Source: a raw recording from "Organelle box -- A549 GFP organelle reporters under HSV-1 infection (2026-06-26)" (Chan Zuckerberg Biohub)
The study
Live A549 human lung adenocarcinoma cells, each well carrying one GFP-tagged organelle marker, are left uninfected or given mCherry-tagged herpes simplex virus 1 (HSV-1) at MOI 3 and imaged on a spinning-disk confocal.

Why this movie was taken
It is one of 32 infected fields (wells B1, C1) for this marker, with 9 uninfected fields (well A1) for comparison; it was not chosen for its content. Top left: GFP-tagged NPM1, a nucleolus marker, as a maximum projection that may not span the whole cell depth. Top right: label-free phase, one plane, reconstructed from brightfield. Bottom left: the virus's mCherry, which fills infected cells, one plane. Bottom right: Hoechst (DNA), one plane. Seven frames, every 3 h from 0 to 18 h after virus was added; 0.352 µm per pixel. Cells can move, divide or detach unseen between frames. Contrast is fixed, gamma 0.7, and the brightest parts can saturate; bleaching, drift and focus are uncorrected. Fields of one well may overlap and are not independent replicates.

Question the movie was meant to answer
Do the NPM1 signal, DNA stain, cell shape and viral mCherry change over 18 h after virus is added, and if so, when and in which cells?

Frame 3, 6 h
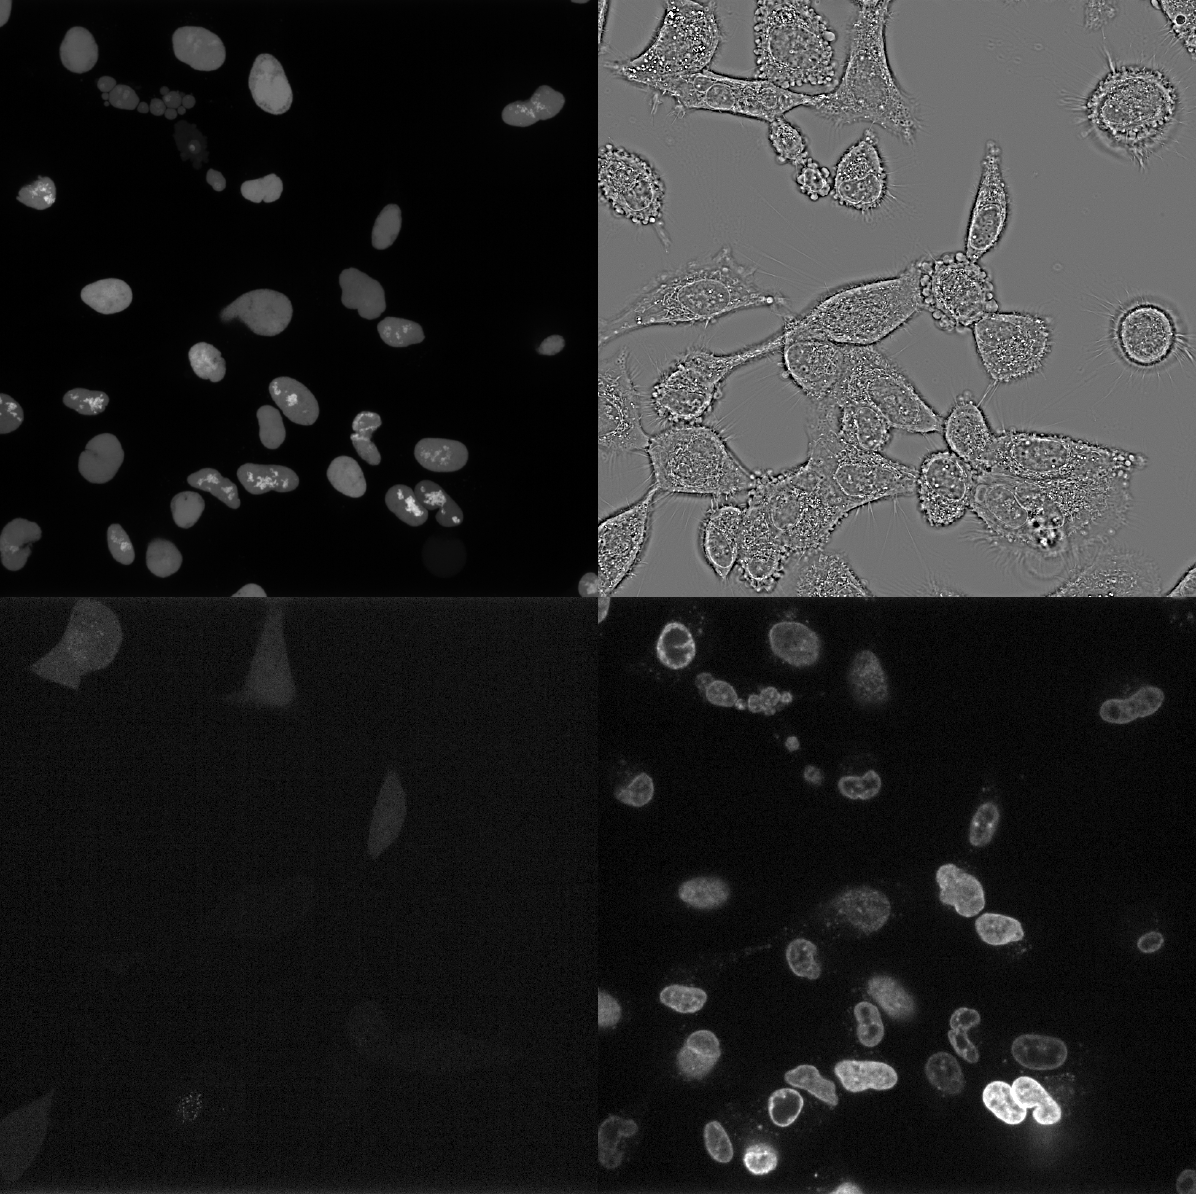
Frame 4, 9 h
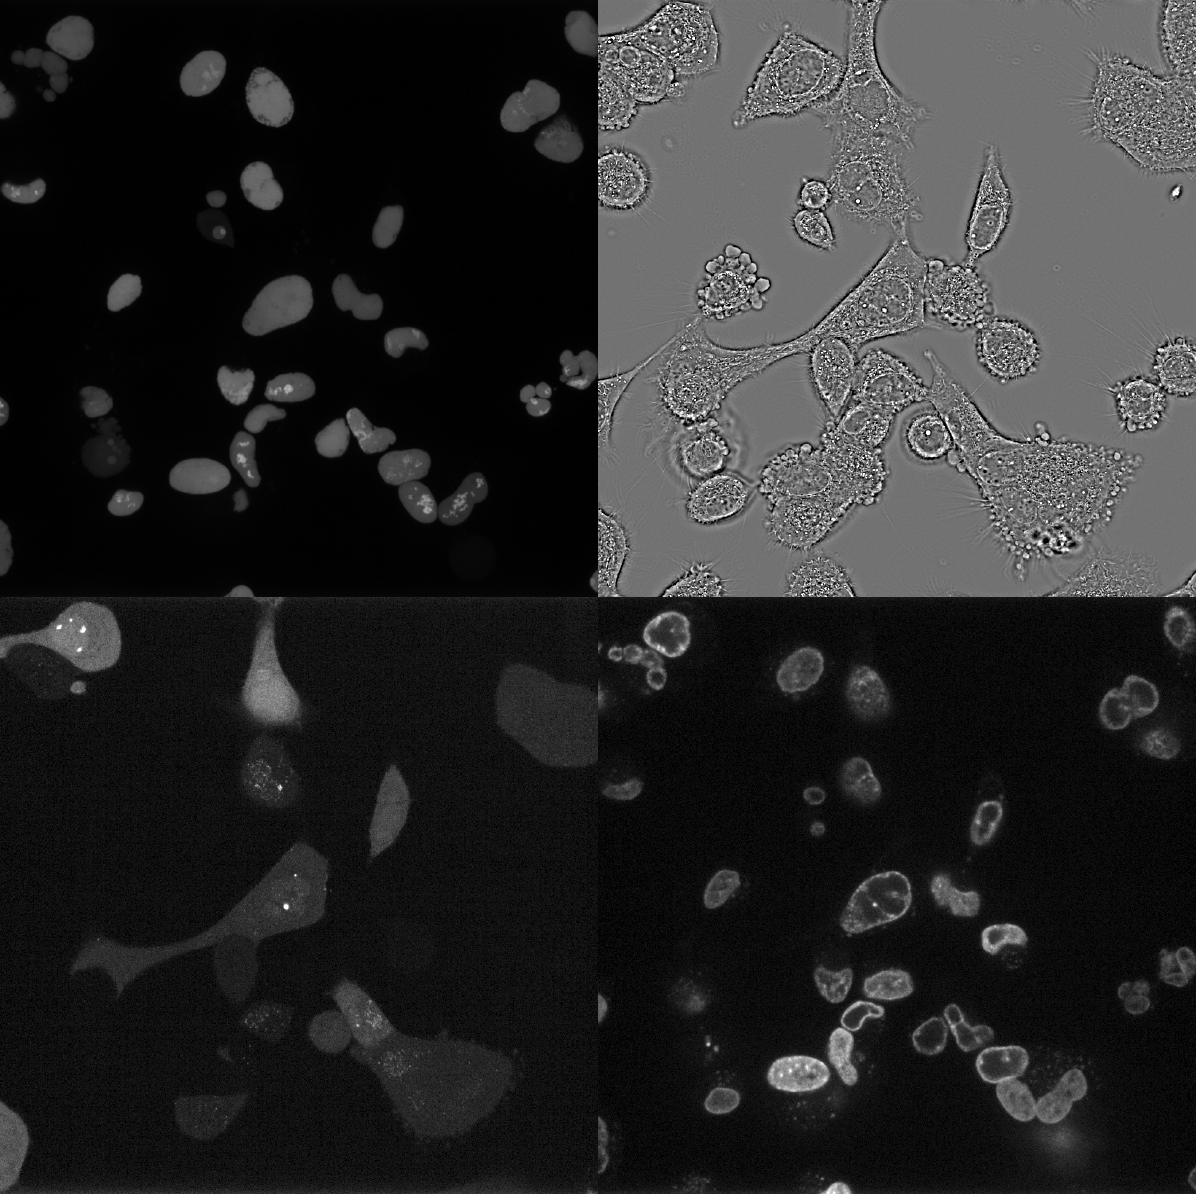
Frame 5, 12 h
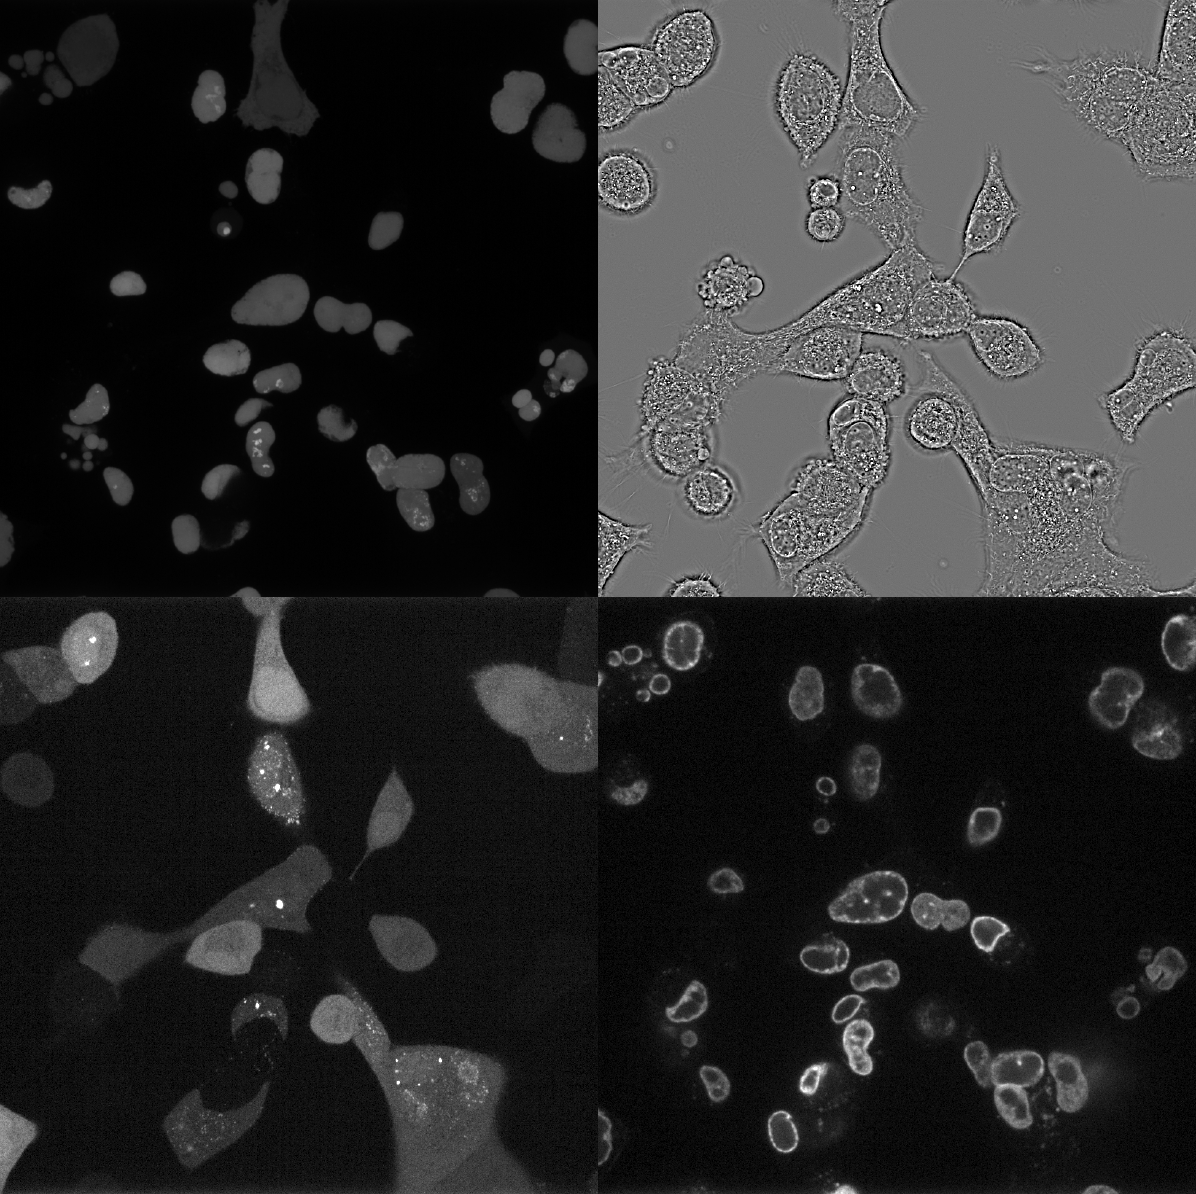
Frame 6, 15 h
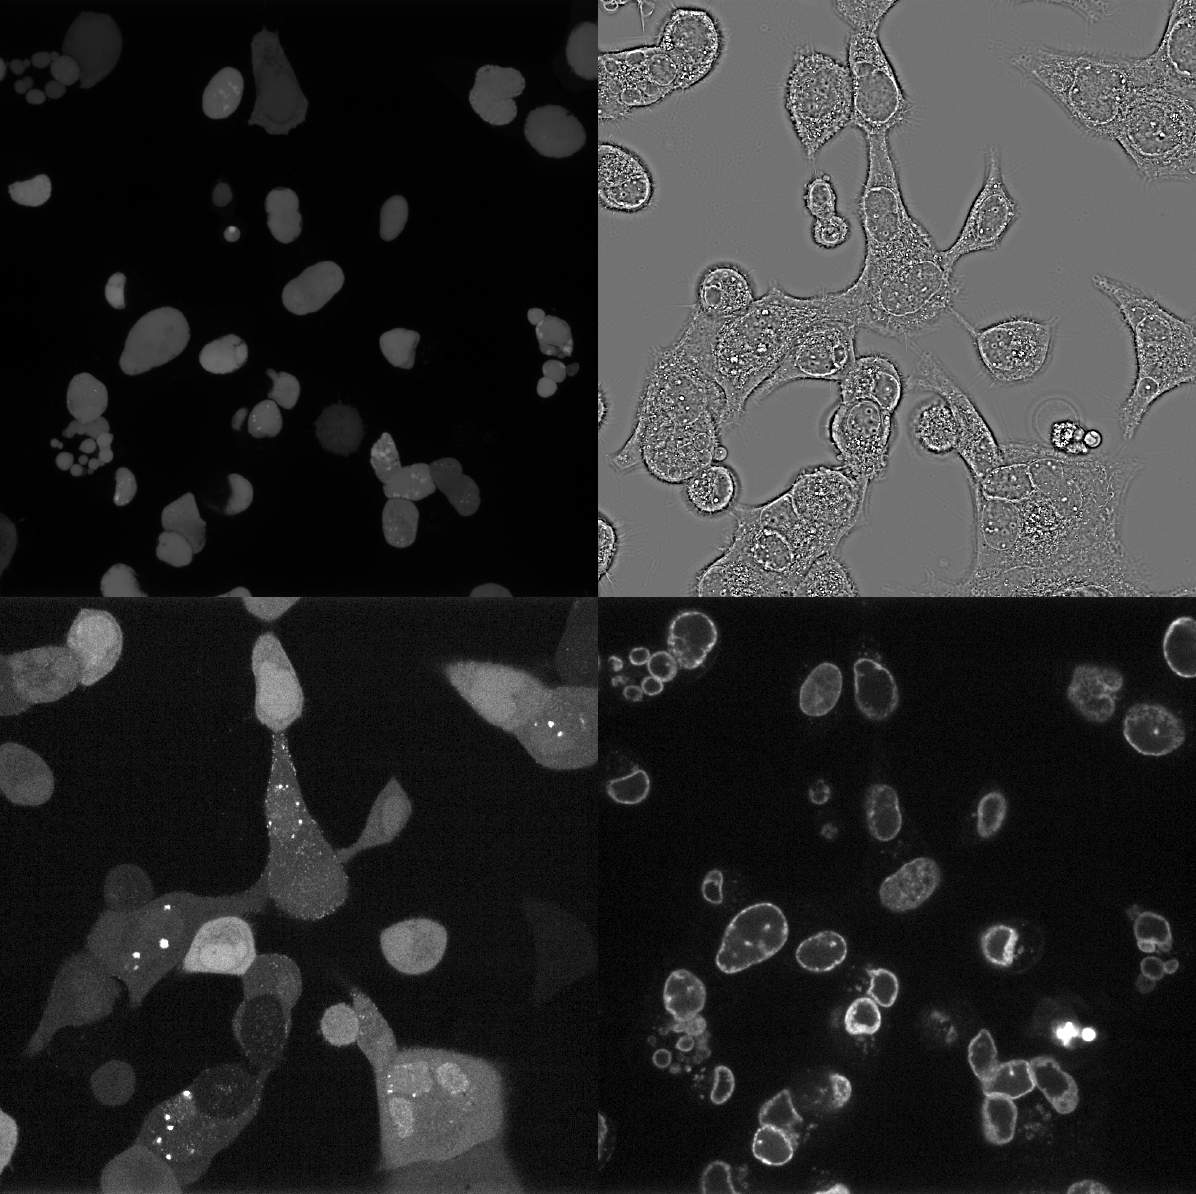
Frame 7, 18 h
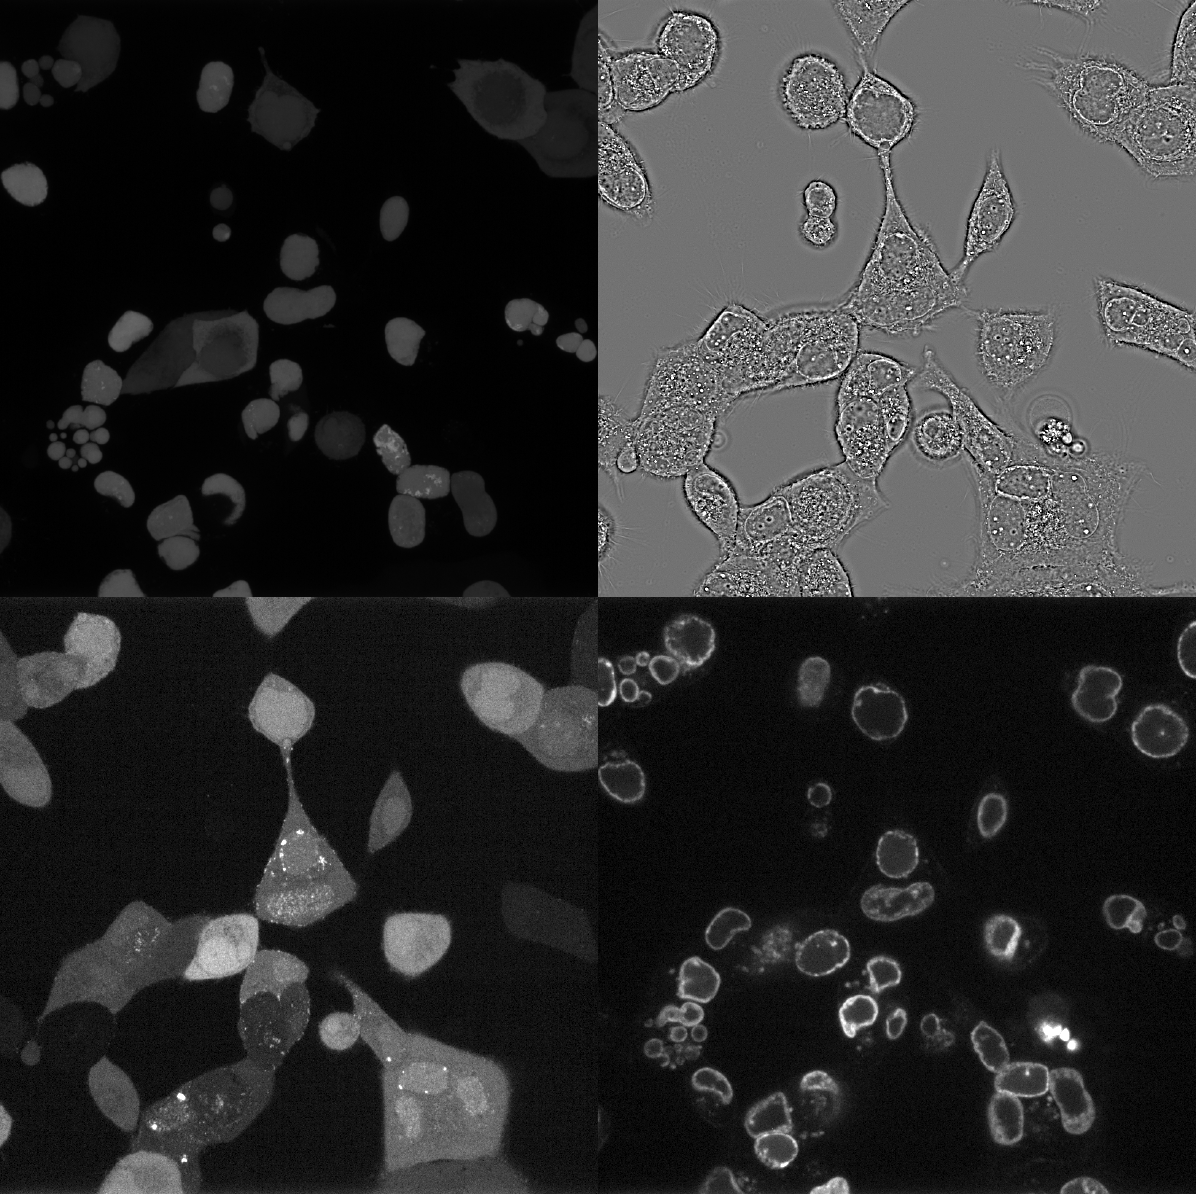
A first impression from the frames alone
NPM1 becomes lower in the nucleus than in the cytoplasm, which leakage alone does not explain. At 18 h these cells show an NPM1-filled cytoplasm around a darker, still outlined nucleus, with a measured nuclear level about 0.6 of the cytoplasmic one. Passive leakage should only equalise the two, as it roughly does in the elongated top cell. Inference: active export, blocked import of NPM1 or exclusion from replication compartments could produce the deficit. NPM1 is a shuttling protein with export signals, so export or blocked import is plausible.

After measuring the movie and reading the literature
Nucleolar protein ends up mostly outside the nucleus
Late in herpes infection, 7 of 15 hand-picked cells that had spilled the normally nuclear protein NPM1 held it at a higher level in the cytoplasm than in the nucleus; why they do so was not tested.

The cause of this pattern is untested: no inhibitor, inert nuclear reporter, lamin or replication-compartment label, or raw stack was available.

What is seen is solid for the two named cells. At 18 h NPM1-GFP fills the cytoplasm around a darker, Hoechst-outlined nucleus. With display gamma undone, nucleus/cytoplasm is 0.67 in the upper-right cell (0.60-0.70 across five definitions) and about 0.7 in the bright-mCherry cell (0.63-0.97, the top value from pixels shared with a dim neighbour). At 15 h both had bright nuclei and an almost dark cytoplasm. The projected total fell only about 15% in the one cell summed.

Across four infected movies I picked 15 leaked cells by eye. Seven are below 1 under every definition, two depend on the definition and six are not inverted. An earlier ring gave 6 of 14. Two other infected movies have clear cases; the third has only a rounded cell. In two uninfected movies the three measurements below 1 (of 514 nucleus-frames, repeated cells) are all mitotic, 0.82-0.96.

Leakage alone should bring NPM1 near the partition of a freely moving protein. mCherry is an imperfect guide: its construct is unstated and it is one plane. It is usable in 5 of the 7 inverted cells, nuclear-high in all 5, with NPM1 at 0.45-0.69 of its ratio. Four non-inverted cells stay near theirs (0.84-1.23), but others lie between. My first reading of two neat classes failed this check; it is a continuum. The first reader's expectation that leakage gives equal levels was also inexact: the top cell is nuclear-high in both channels.

A maximum projection should usually hide a nuclear deficit by adding overlying cytoplasm. The mitotic controls show that it can still display a shallow dip, so the mildest infected ratios are not decisive, and incomplete stack depth remains possible.

I favour late failure of containment followed by cytoplasmic partition of NPM1 through retention or lost nuclear binding. Export, blocked import and size-selective exclusion stay open. The top cell was leaked at 15 h and uninverted at 18 h, which weakly argues against a uniform export programme.

The record has no paper. The nearest work opened reports UL24-linked redistribution of B23/NPM1 by HSV-1; NOP53 moves to the cytoplasm, and late pore dilation offers a leakage route. A nuclear NPM1 level below the cytoplasmic one was not found in ten searches of open papers, which cannot exclude it. The original stacks with an inert reporter would decide.

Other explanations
1. Active export or blocked import with an otherwise working envelope (about 0.2). For: mCherry N/C does not move at the transition in two named cells (1.43 to 1.46, 1.39 to 1.45), the rim stays, NPM1 has import and export signals. Against, weakly: the top cell was leaked at 15 h (1.44) and not inverted at 18 h (1.73). Not tested.
2. Exclusion from a nucleus filled with replication compartments or capsids (about 0.15; may combine with the main explanation). For: marginalised Hoechst, flat low nuclear GFP. Against general crowding: nuclear-high mCherry in 5 of 5 usable inverted cells. Size-selective exclusion of NPM1 complexes is not ruled out.
3. Projection, thickness or optics (about 0.1). A maximum projection should usually add cytoplasm over the nucleus and raise N/C; the stack caught bright nuclei in the two named cells 3 h earlier, and neighbours in the same frame are not inverted. But projection does not erase a dip: mitotic controls show 0.82-0.96 over chromosomes, so mild ratios (C_1_8 round, part of B_1_4 right's range) are not beyond this control. Incomplete stack depth cannot be excluded.
4. Cleaved GFP tag (about 0.03): free GFP should follow mCherry and not be nuclear-poor; not tested.
5. Mitosis (about 0.02): condensed chromosomes in controls, interphase-like rims in inverted cells.

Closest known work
Nearest opened: PMC3019417 (abstract). Same: HSV-1 redistributes B23/NPM1, involving UL24. Differs: no nuclear level below the cytoplasmic one reported there; the full 2011 Virology paper was not read.
PMC5923502 (passages): nucleolar NOP53 moves to the cytoplasm in HSV-1 infection and deleting its NES blocks this. Same kind of move, different protein; no match for NPM1 or B23.
PMC6584977 (passages): HSV-1 dilates nuclear pores and impairs the envelope late (figures at 12-16 h, Vero). A leakage route; the passages read do not treat NPM1.
PMC10535440 (passages): restates UL24 and B23; studies export of UL24.
PMC4704560 (passages): NPM1 binds HSV US11, found mainly in the cytoplasm; a possible anchor.
PMC7575006 (abstract only): NPM1 moves to nucleoplasm and cytoplasm in circovirus infection.
PMC12204162 (searched): HSV-1 aggregates of ribosome biogenesis factors; no NPM1 passage.
Left as new: N/C of NPM1 below 1 within an outlined nucleus, in part of the leaked cells, within 3 h in the two named ones.

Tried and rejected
- First segmentation script printed nothing; rewritten.
- Automated rings missed many leaked cells, so cells were chosen by eye; 7 of 15 is not an incidence. About 141 nuclei were segmented at 18 h in the four infected movies, with misses.
- An apparent match of five equalising cells to mCherry within 6% did not survive other ring definitions: upper-left fell to 0.58-0.92. Four remain at 0.84-1.23.
- C_1_0 left at 15 h (0.71) missed the nucleus and is discarded; B_1_4 a and b at 15 h include background, so 2.90 and 2.06 are inflated.
- Rings near cell edges inflate N/C in both channels; a check drops a 4-pixel margin.
- A 0 h flag in the main movie is a condensed, dying-looking cell.
- Strong mCherry is not required: B_1_4 top left is very weak in mCherry (infection status unclear) and already 1.00 at 15 h.
- Bleaching cannot make the spatial inversion; projected sums are approximate.

